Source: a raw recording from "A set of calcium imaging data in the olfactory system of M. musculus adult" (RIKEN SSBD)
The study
The authors use two-photon GCaMP imaging in living adult mice, from sensory neurons to mitral/tufted cells, to compare activity during nasal airflow (natural breathing, artificial sniffing or continuous flow) and during odors at several dilutions.

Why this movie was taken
It is one trial of a series pairing acetophenone or guaiacol with periodic or continuous airflow. Here: acetophenone 1:100, periodic airflow, one artificial sniff per 0.6 s (both inferred from file labels; sniff period also from the series' signals). The tissue is olfactory bulb, mitral/tufted cells, probably their dendrites in glomeruli (inferred). Both panels show the same 509 x 24 µm strip. Top: GCaMP fluorescence (gray, brighter when calcium rises). Bottom: dF/F against the mean of 47-52 s; black no change, red +30%, yellow +80%, white +150% or more, blue -25%, cyan -50%. Frames are 0.106 s apart, each the mean of 3 scans, covering 47.0-68.8 s of a 76 s recording. Odor times are not recorded; onset near 54 s is inferred from other trials, offset unknown. No motion or bleaching correction; detector offset not subtracted; blurring hides fine detail.

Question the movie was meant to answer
Does fluorescence change along the strip during sniff-like airflow and around odor delivery, and if so where, when and in which direction?

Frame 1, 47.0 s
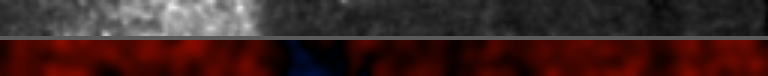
Mitral and tufted cells, the output neurons of the olfactory bulb, appear to be mildly active before any odor is expected. Each normally sends a primary dendrite into one glomerulus, where axons of sensory neurons sharing one receptor release glutamate onto it. Depolarization then admits calcium, which GCaMP reports, while periglomerular and granule cells shape the response by inhibition. In other work, sensory neurons respond to airflow pressure as well as odorants, so sniffing alone can drive this pathway rhythmically. The experiment asks how acetophenone input, probably arriving near 54 s, adds to activity set by a sniff every 0.6 s.

One sharply bounded territory has much brighter resting GCaMP than its neighbor, probably a glomerular tuft with dense or strongly expressing dendrites; brightness alone does not make it more active. Relative to the 47-52 s mean, calcium signal is modestly raised on both sides of that boundary, roughly 10-20%, while a small patch just beyond the bright territory sits slightly below its mean. Such a shared elevation fits a sniff-locked peak, but one frame cannot separate it from slower spontaneous activity, bleaching or motion. The low patch could be inhibition, or noise in dim tissue.

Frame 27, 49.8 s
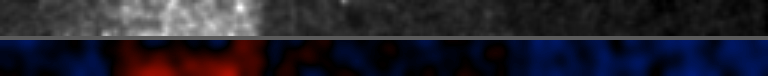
Before the expected odor, the bright territory's mitral/tufted dendrites gain and lose calcium once every 0.6 s, in step with the artificial sniffs. Calcium peaks about 30% above its mean at 47.4, 48.1, 48.7 and 49.2 s and falls to about 30% below between peaks. Sniffing therefore probably drives it, and maps 1.8 s, or three sniffs, apart nearly repeat (47.0 and 48.8, 48.0 and 49.8 s). Mechanically activated sensory axons could deliver a glutamate pulse each cycle, with inhibition and calcium clearance bringing the signal down between pulses.

The territories are not in step. At 48.0 and again at 49.8 s, the bright territory is slightly above its mean while the flank before it and the far end are below, and the tissue just past the boundary barely changes. This fits glomeruli with their own sniff phases. The bright tuft probably rises first, though the unsubtracted offset shrinks swings in dim tissue. The boundary stays put, arguing against lateral motion. The earlier elevation now looks like one phase of this rhythm, not bleaching.

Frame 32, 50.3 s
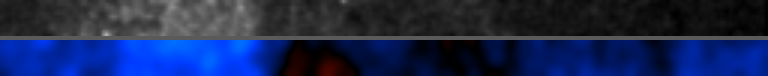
The mitral/tufted dendrites complete most of one sniff cycle, with no odor yet expected. Calcium in the bright territory peaks at 49.9 s, about 32% above its mean, is already declining at 50.0 s, passes its mean near 50.1 s and reaches a trough 25-30% below it by 50.2-50.3 s. The steep rise and fall suggest a brief glutamate pulse from sensory axons, followed by calcium clearance and probably local inhibition.

The territories follow in sequence: the flank and far end join by 49.9-50.0 s, while the dim middle stretch is most elevated at 50.0-50.1 s, with a much smaller swing. This strengthens the case for territory-specific sniff phases.

The small patch just past the boundary swings only a few percent and is also out of step: it is barely above its mean at the tuft's peak, dips as the tuft falls, and is already slightly raised at 50.3 s while the tuft is at its trough. Its small dip at 47.0 s, five and a half sniffs earlier and likewise on the tuft's falling phase, therefore looks less like noise. An input that arrives slightly earlier in the sniff, or lateral inhibition, could explain it.

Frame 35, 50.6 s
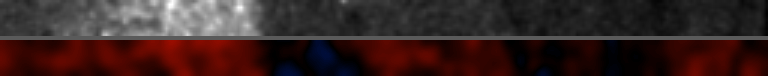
The next sniff recruits the mitral/tufted dendrites again, still before the expected odor. Calcium in the bright territory jumps from its trough to about 30% above its mean within one frame (50.3 to 50.4 s), holds at 50.5 s, and falls to roughly 15% by 50.6 s. The previous fall to the trough took about 0.3 s. This fast-rise, slower-fall shape suggests synchronous glutamate release from sensory axons, then clearance, with GCaMP kinetics shaping both phases.

The order repeats: the bright territory leads, the flank and far end rise clearly by 50.5 s, and the dim middle is still strengthening at 50.6 s. The current map resembles 47.0 s, six sniffs earlier, supporting phase-locking to airflow.

The patch past the boundary is not a simple mirror image: it is near its mean at 50.4-50.5 s and dips only at 50.6 s, as its neighbor declines. Delayed lateral inhibition or a shifted input phase fits this, but axial motion could too.

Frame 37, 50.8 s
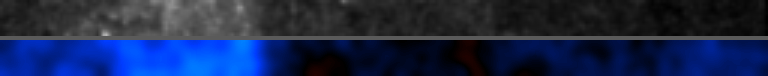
Between sniffs, the mitral/tufted dendrites lose the calcium they had just gained, still with no odor expected. The bright territory falls from about 12% above its mean at 50.6 s to roughly 10% below at 50.7 s and about 30% below at 50.8 s, matching its trough just under one 0.6 s cycle earlier. Because the reference averages over sniffs, this is probably the between-sniff level rather than proof of inhibition below rest.

Territories decline in the order they rose. The flank drops with the bright tuft by 50.7 s, the far end is then near its mean, and the dim middle keeps patchy elevation before fading by 50.8 s. Offset input timing could delay both rise and fall.

The patch past the boundary falls slightly with its neighbor at 50.7 s, then begins to recover by 50.8 s while the tuft is still dropping, so it is shifted in phase rather than opposed. The tuft's bright points persist through the fall, arguing that calcium, not a focus shift, makes most of the change.

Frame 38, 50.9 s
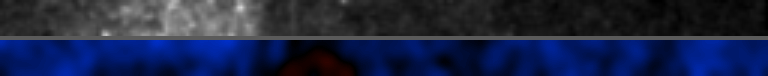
The bright territory's mitral/tufted dendrites start to regain calcium for the next sniff, with no odor yet expected. Their signal climbs from about 30% below its mean to roughly 10-13% below, with the largest recovery next to the boundary, where the trough had been deepest. This is smaller than the trough-to-peak jump at 50.3-50.4 s, but probably not a weaker sniff: a 0.6 s cycle does not divide evenly into frames, so this one likely averages across the upstroke as sensory axons begin a new glutamate pulse.

The other territories have not joined fully. The flank recovers by only about 5%, while the far end slips slightly and the dim middle falls to about 7-10% below its mean. One stretch rising as another still declines supports offset sniff phases over a uniform brightness change.

The patch past the boundary is already back at or just above its mean, ahead of its neighbor's peak. It rises together with the tuft but leads it slightly, which fits an earlier sensory input better than mirroring.

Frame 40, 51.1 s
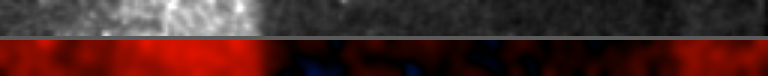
The mitral/tufted dendrites of the bright territory complete the next sniff upstroke, still before the expected odor. Calcium there jumps to roughly 32% above its mean at 51.0 s, matching the 49.9 s peak, then eases to about 25% by 51.1 s. The partial rise at 50.9 s was therefore probably the start of a full-sized sniff response, with sensory axons releasing a synchronous glutamate pulse and clearance already beginning.

The flank and far end are only about 10% up at 51.0 s and reach roughly 15% at 51.1 s, while the bright tuft declines. At 51.0 s the far end is rising while the adjoining part of the dim middle remains 4-8% below its mean, reaching or slightly passing its mean one frame later. Such a border suggests neighboring glomeruli with different input timing, and argues against a uniform brightness change.

The patch past the boundary rises only about 2% at the tuft's peak, then returns to its mean as its neighbor begins to decline. Its sniff response is thus tiny, with no sustained inhibition visible.

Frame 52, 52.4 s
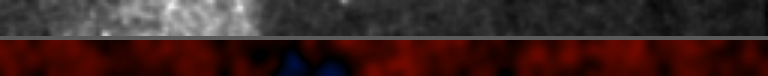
The mitral/tufted dendrites continue through two more sniff cycles, still before the expected odor, with no clear drift in the rhythm. Calcium in the bright territory falls to about 18% below its mean at 51.3 s and 32% below at 51.5 s, is rising by 51.6 s, drops again to roughly 25-28% below at 52.0-52.1 s, then reaches about 25% above at 52.2-52.3 s. By 52.4 s it is only about 7% above, while parts of the dim middle are still about 10% up. Clearance in the leading tuft thus overlaps late calcium entry elsewhere.

The dim middle, earlier treated as one territory, now appears to contain at least two. Its farther half is slightly raised at 51.3 s while the nearer half is low; at 52.2 s this reverses across nearly the same border. A recurring border probably separates dendrites of different glomeruli with offset sensory input.

The patch past the boundary stays within a few percent of its mean: it is lowest at about 52.0 s, as the tuft falls, and recovers by 52.1 s, while the tuft is still in its trough. The repeat supports a small, sniff-locked, slightly leading response.

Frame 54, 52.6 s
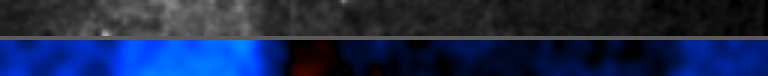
The mitral/tufted dendrites enter another between-sniff trough, still before the expected odor, as calcium is cleared faster than it enters. The bright territory drops from about 7% above its mean to about 14% below at 52.5 s and just over 30% below now, in step with the 52.0-52.1 s trough one cycle earlier.

The deep trough spans roughly 100 µm and ends fairly sharply on both sides, even though resting brightness varies within it. A stretch of that size falling together is consistent with one mouse glomerulus, where dendrites share sensory input and local inhibition. The flank falls less, to 15-20% below.

The dim middle again lags: parts are still slightly raised at 52.5 s, after the tuft has dropped, and most is only about 3-6% below now. The far end goes negative before it.

The patch past the boundary is slightly above its mean, as at 50.3 s, before its neighbor has begun to rise. Its early recovery thus recurs; an earlier input or weak local inhibition remains unresolved.

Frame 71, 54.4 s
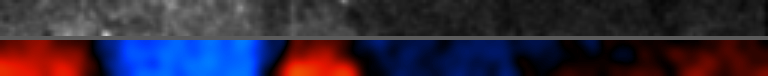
Acetophenone has probably reached the nose: mitral/tufted dendrites in two territories gain calcium at a phase when they normally lack it. Until 54.3 s the sniff rhythm runs as before. By 54.4 s, when the whole strip should be near or below its mean, the flank is about 20-30% up and the patch past the boundary averages about 23%, reaching 40% or more in part. One sniff earlier, at 53.8 s, the flank was about 15% below and the patch near its mean.

The bright territory between them sits in its ordinary trough, about 30% below, so it shows no odor response yet. This selectivity fits sensory axons with acetophenone-sensitive receptors releasing glutamate in particular glomeruli. The far end, about 8% up instead of below, may be joining, while the nearer dim middle stays slightly low.

The patch, about 50 µm wide, now looks like a separate glomerulus with its own input. Motion is unlikely to explain so large a new rise.

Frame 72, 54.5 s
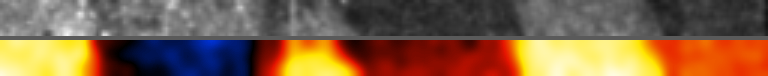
Acetophenone input spreads to a third, later-starting territory, which shows the largest rise relative to its own baseline. The farther half of the dim middle, near its mean at 54.4 s, jumps to about 115% above it in one frame, and its resting-dim tissue now stands out in raw fluorescence. The earlier responders keep climbing, the flank to about 105% and the patch to about 75%, while the far end reaches about 45%. Sensory axons to different glomeruli probably cross threshold at different times, depending on receptor sensitivity and local inhibition.

The steep edges, roughly 95 µm apart, suggest one glomerulus. One edge follows the border already seen during sniffing, so the same input territories appear to carry both signals. The nearer half rises only 15-20%, which could be weak input or scattered light.

The bright territory recovers to about 5-10% below its mean, close to 50.9 s, six sniffs earlier. That is its ordinary upstroke, with no odor response needed to explain it.

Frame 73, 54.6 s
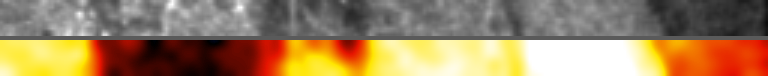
Acetophenone now strongly recruits a fourth territory, the nearer half of the dim middle, whose mitral/tufted dendrites jump from 15-20% to roughly 100-120% above their mean in one frame. Its small rise at 54.5 s was therefore probably the onset of its own delayed response, rather than weak input or scattered light. The farther half climbs further, to 150% or more, and a narrow, less elevated seam still separates the two, consistent with neighboring glomeruli receiving different sensory axons.

The first responders have stopped climbing: the flank holds near 90-110%, while the patch eases to about 60-90% and the far end slips slightly. Early responders are thus leveling off as later ones surge, perhaps through adaptation, local inhibition or the end of the sniff's input.

The bright territory reaches only about 0-15% above its mean, against roughly 35% at 51.0 s, six sniffs earlier. Lateral inhibition from its active neighbors could blunt this peak, but a slightly late sniff could too; the next frame should help decide.

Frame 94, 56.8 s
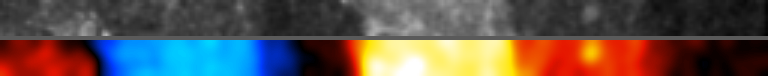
Under continued acetophenone, the bright territory's mitral/tufted dendrites become suppressed while their neighbors respond. At 55.4 s the tuft is about 20% below its mean, against about 12% above at the same sniff phase at 50.6 s. At 56.5 s it is still 12% below, against roughly 25% above at 51.1 s, and its troughs deepen to about 40% below. A late sniff can hardly explain repeated lost peaks. Acetophenone could reduce this glomerulus's own sensory input, or odor-driven interneurons could inhibit it. In other work, suppressed mitral/tufted glomeruli nearly always lost glutamate input as well, with little sign of lateral inhibition (PMC8059884).

The activated territories diverge. The nearer dim middle stays more than 100% above its mean, yet still pulses with each sniff, exceeding the 150% ceiling at its peaks. The farther half and the flank follow each sniff more deeply, the farther half swinging between about 40% and 140% or more, the flank between 10-25% and 105-125%; the flank's earlier leveling was thus sniff phase, not adaptation. The patch and far end fade to near their means, and the patch's tuft-side part goes below, suggesting adaptation or growing inhibition.

A spot about 10 µm wide in the farther half stays elevated between sniffs, probably a juxtaglomerular cell body.

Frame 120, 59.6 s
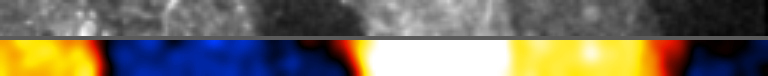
Acetophenone drive has settled into a sniff-locked pattern: moments three sniffs apart nearly repeat (56.8 and 58.6 s, 57.8 and 59.6 s), so the apparent climb from 56.8 to 58.2 s is probably different sniff phases rather than slow recruitment. The flank's mitral/tufted dendrites swing from about 15-20% to 120-125% above their mean without losing amplitude. The farther dim middle swings from roughly 35-45% to 120-140%, and its peaks have slipped by about a fifth since the first odor sniffs of this interval, a mild adaptation. The nearer half also pulses with every sniff, from about 115% to above the 150% ceiling, but never comes near its resting level, so its sniff input rides on sustained activity or incomplete calcium clearance.

The bright territory still follows each sniff, but from a lower level. At 58.2 s it only reaches its mean, against about 25% above at the matching phase at 52.2 s, while its trough, about 40% below, is only about 10% deeper. Suppression thus mainly trims the peak, through weaker sensory input or lateral inhibition.

The far end is about 8% below its mean at 58.2 s, as the responders peak, and slightly above it as they decline; sniff-timed inhibition is possible, though the change is small.

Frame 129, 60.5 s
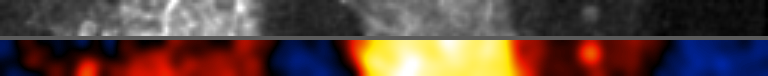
Acetophenone has probably just left the airflow: one sniff cycle reverses the odor pattern, releasing the suppressed tuft and leaving two responders without their expected rise. Through 60.4 s the odor rhythm persists, with the bright territory peaking slightly above its mean at 60.0 s, its best peak since the suppression set in, and returning to a deficit of almost 40%. By 60.5 s its mitral/tufted dendrites are about 15% above the mean, against about 20% below one sniff earlier, at 59.9 s.

In the same comparison the flank falls from about 75% to near its mean, and the farther dim middle from about 55% to about 15%, except its probable cell body at 35-40%. Loss of odor-driven sensory input, and of the lateral inhibition it recruits, would explain both directions; removal of a direct acetophenone effect on the tuft's own sensory neurons could too.

The nearer dim middle still holds roughly 115%, probably through slow calcium clearance or lingering activity. One sniff cannot yet prove odor offset.

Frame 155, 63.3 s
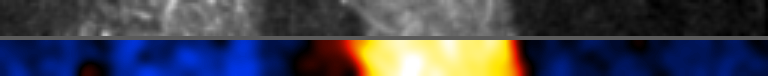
Acetophenone input has very probably ended, since the odor-driven surges do not return in the flank or farther dim middle, while the sniff rhythm itself never stops. The bright territory's mitral/tufted dendrites peak every 0.6 s, at 60.7, 61.2, 61.8, 62.4 and 63.0 s. The first three peaks reach about 40% above their mean, more than before odor, so release from suppression overshoots briefly.

The flank falls 15-25% below its mean and for about three sniffs barely follows the tuft, although it did so before odor. It rejoins from 62.5 s and reaches almost 20% above by 63.1 s. Adapted sensory axons recovering over about 2 s, or fading inhibition, could explain this. The far end sits about 10% low and has lost most of its earlier sniff swing, while the farther half drifts to about 5-9% below. Its probable cell body loses its calcium gradually, from about 35-40% to near its mean by 62.3-62.9 s.

The nearer dim middle stays above 100%, declining slightly and pulsing as the tuft falls. Such a plateau makes slow clearance an insufficient explanation; continued depolarization or residual odor input is more likely. The tuft recovers while this neighbor remains active, which is thus probably not its main suppressor.

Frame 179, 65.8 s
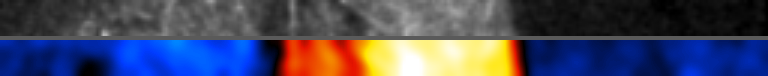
The bright territory's mitral/tufted dendrites ride each sniff as before odor, with calcium about 25-33% above their mean at 63.6, 64.2 and 65.4 s and about 30% below at 64.6 and 65.8 s. The flank now follows at full size or more, reaching about 26% at 63.6 s and 34% at 65.4 s, so its loss of sniff response was temporary; adapted sensory input has probably recovered.

The patch past the boundary now responds far beyond its pre-odor swings, and gains with every sniff: its peaks climb from about 4% at 63.3 s through 15, 24 and 37% to 55% at 65.7 s, each time while the tuft is falling or low. Such stepwise growth at one sniff phase points to a glomerulus recovering its response, through release from odor-evoked inhibition or sensory block, residual odor, or rebound. A thin dendrite-like process stands out as its calcium rises.

The nearer dim middle remains active, but pulses from about 90-100% to 120%, rising as the tuft falls. Sniff-timed input thus probably rides on sustained depolarization. The farther half and far end stay about 5-10% low.

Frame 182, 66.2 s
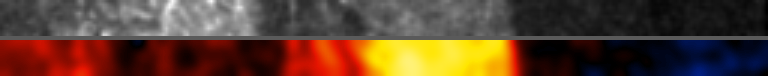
The bright territory's mitral/tufted dendrites run through another full-sized sniff response. Calcium jumps from just under 30% below their mean to about 22% above in one frame, peaks near 27% at 66.0 s and falls to about 8% by 66.2 s. The flank rises alongside, to about 32%, and stays up longer, supporting recovered sensory input.

The patch falls to about 18% above its mean at the tuft's peak, then regains about 30% as the tuft declines. Even this low point lies above its pre-odor average, so the whole cycle is elevated; residual odor drive, lifted inhibition or rebound could do this. At the matching sniff phase at 50.6 s it was at or just below its mean and about to dip, so its timing has probably shifted from slightly ahead of the tuft to nearly opposite it.

The nearer dim middle eases to roughly 85-90%, again falling while the tuft is high. The farther half climbs late, but only from about 10% below to near its mean, and the far end remains slightly low. Lingering inhibition or adapted input could hold both down.

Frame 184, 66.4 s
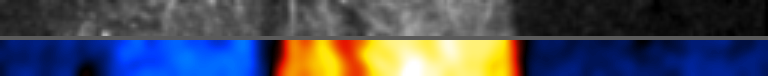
The sniff now splits the mitral/tufted dendrites into two opposed groups. The bright territory's calcium clears from about 8% above its mean to about 13% below at 66.3 s and 29% below at 66.4 s, its usual trough. The flank follows later, slipping to roughly 10% below.

Meanwhile the patch jumps from about 30% to 66% in one frame, then holds near 63%, and the nearer dim middle rebuilds from about 86% to 113%, with one spot near 150%. Delayed sensory input or release from sniff-timed inhibition could place their rise in the tuft's falling phase.

About one cycle earlier, at 65.7 s, the patch peaked at only 55%, so its response is still growing well after the presumed odor offset. Residual odor, lifted inhibition or rebound excitability could explain this. Fine processes there stand out as their calcium rises, and the pattern of structures is otherwise kept, so motion probably contributes little.

A less elevated oblique seam follows a dim gap between patch and nearer middle, consistent with a border between two glomeruli. The farther half falls to about 8% below, still unrecruited.

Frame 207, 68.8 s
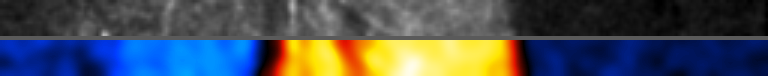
The mitral/tufted dendrites have settled into a split after-odor state that repeats over four more sniffs. At matching phases, the bright territory rises to about 27-29% above its mean (67.2 and 68.4 s) and clears to 26-34% below (66.4, 67.5 and 68.8 s). The flank swings with it to 33-37%, so sniff-driven input has recovered in both.

The patch does the reverse, and its whole range is drifting up: its low phase climbs from about 27-30% to 37-43%, and its peaks from 66% at 66.3 s through 80, 83 and 88% to 95% at 68.7 s. Growth at fixed phase rules out sampling, and elevation throughout the cycle makes axial motion alone unlikely. The nearer dim middle also pulses out of step with the tuft, between roughly 80-90% and 100-115%, but is slowly declining, so the two are not following one shared aftereffect. If odor lingers at falling concentration, the patch could be driven more as inhibition or sensory block lifts; intrinsic rebound is an alternative.

The farther half stays slightly below its mean, and the far end about 10% below with almost none of its pre-odor sniff swing. Airflow and odor thus act territory by territory, in both directions, and these aftereffects outlast the film.

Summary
Sensory axons drive mitral/tufted dendrites glomerulus by glomerulus, while local inhibition probably shapes their calcium. From 47 to 54.3 s, artificial sniffs alone drove a 0.6 s rhythm. The bright territory swung about 30% above and below its mean, the flank and far end followed by less than a tenth of a second, and the dim middle lagged with smaller swings. Acetophenone probably arrived near 54.4 s: the flank and patch responded first, then the farther dim middle (54.5 s) and the nearer half (54.6 s), reaching roughly 75% to over 150%. The bright territory instead lost its sniff peaks. By 56.8-59.6 s the flank and farther half pulsed deeply with each sniff, the nearer half pulsed on a high plateau, and the patch and far end had faded. Near 60.5 s odor input probably ended: the tuft recovered, overshooting to about 40% for three sniffs, while the flank and farther half dropped. The flank regained its sniff response from 62.5 to 63.6 s; the far end largely did not. The nearer half stayed active, declining slowly, and from about 63.3 s the patch grew with every sniff to 95% by the film's end at 68.8 s, both pulsing out of step with the tuft.

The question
Clearly for whether, where and in which direction; partly for odor timing and cause. Sniffing alone raises and lowers calcium, most strongly in the bright territory (49.9 against 50.3 and 50.8 s), with offset phases elsewhere (51.0, 52.2 s). In a continuous-airflow acetophenone trial of the series this rhythm is absent before odor, so it needs the airflow pulses. Around the inferred odor onset, calcium rises in the flank, patch and both halves of the dim middle, less at the far end (54.4-54.6 s), while the bright territory's peaks are suppressed (55.4, 56.5, 58.2 s). Its release at 60.5 s suggests offset, and opposed aftereffects persist to 68.8 s. The second acetophenone recording of the series shows the same onset order, suppression and aftereffects. Lateral motion is negligible here. Unrecorded odor times, clipping at 150% and the unsubtracted offset limit mechanism and comparison of amplitudes between territories.

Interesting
1. Acetophenone trims the bright tuft's sniff peaks more than its troughs. With continuous airflow it also pushes this tuft below its steady baseline, and guaiacol excites the same tuft, so the suppression is odor-specific. Reduced sensory input is at least as likely as lateral inhibition: elsewhere, suppressed mitral/tufted glomeruli nearly always lost glutamate input too (PMC8059884). The suppression is fairly certain, its cause is not; the nearer dim middle is probably not the main suppressor, since it stays active after release. Imaging glutamate and calcium together in this glomerulus, then blocking GABA receptors, would separate these.

2. After presumed offset, the patch grows at matched sniff phases. The repeat shows it too, but the continuous-airflow trial does not, so the growth probably needs sniff pulses; slow intrinsic rebound alone is less likely. Sniffs may keep drawing in residual odor, or drive a glomerulus left more excitable. The nearer half's plateau, in contrast, outlasts odor with or without sniffs. I am confident of the pattern, not the mechanism. A photoionization detector at the nose, longer recordings and stopping the sniffs after odor would help.

3. Odor recruits territories in sequence over about 0.2 s, and the earliest are not the strongest. Latency may carry information separate from amplitude. The order appears in both acetophenone recordings with periodic airflow; repeating dilutions at fixed sniff phase with faster imaging would test it.

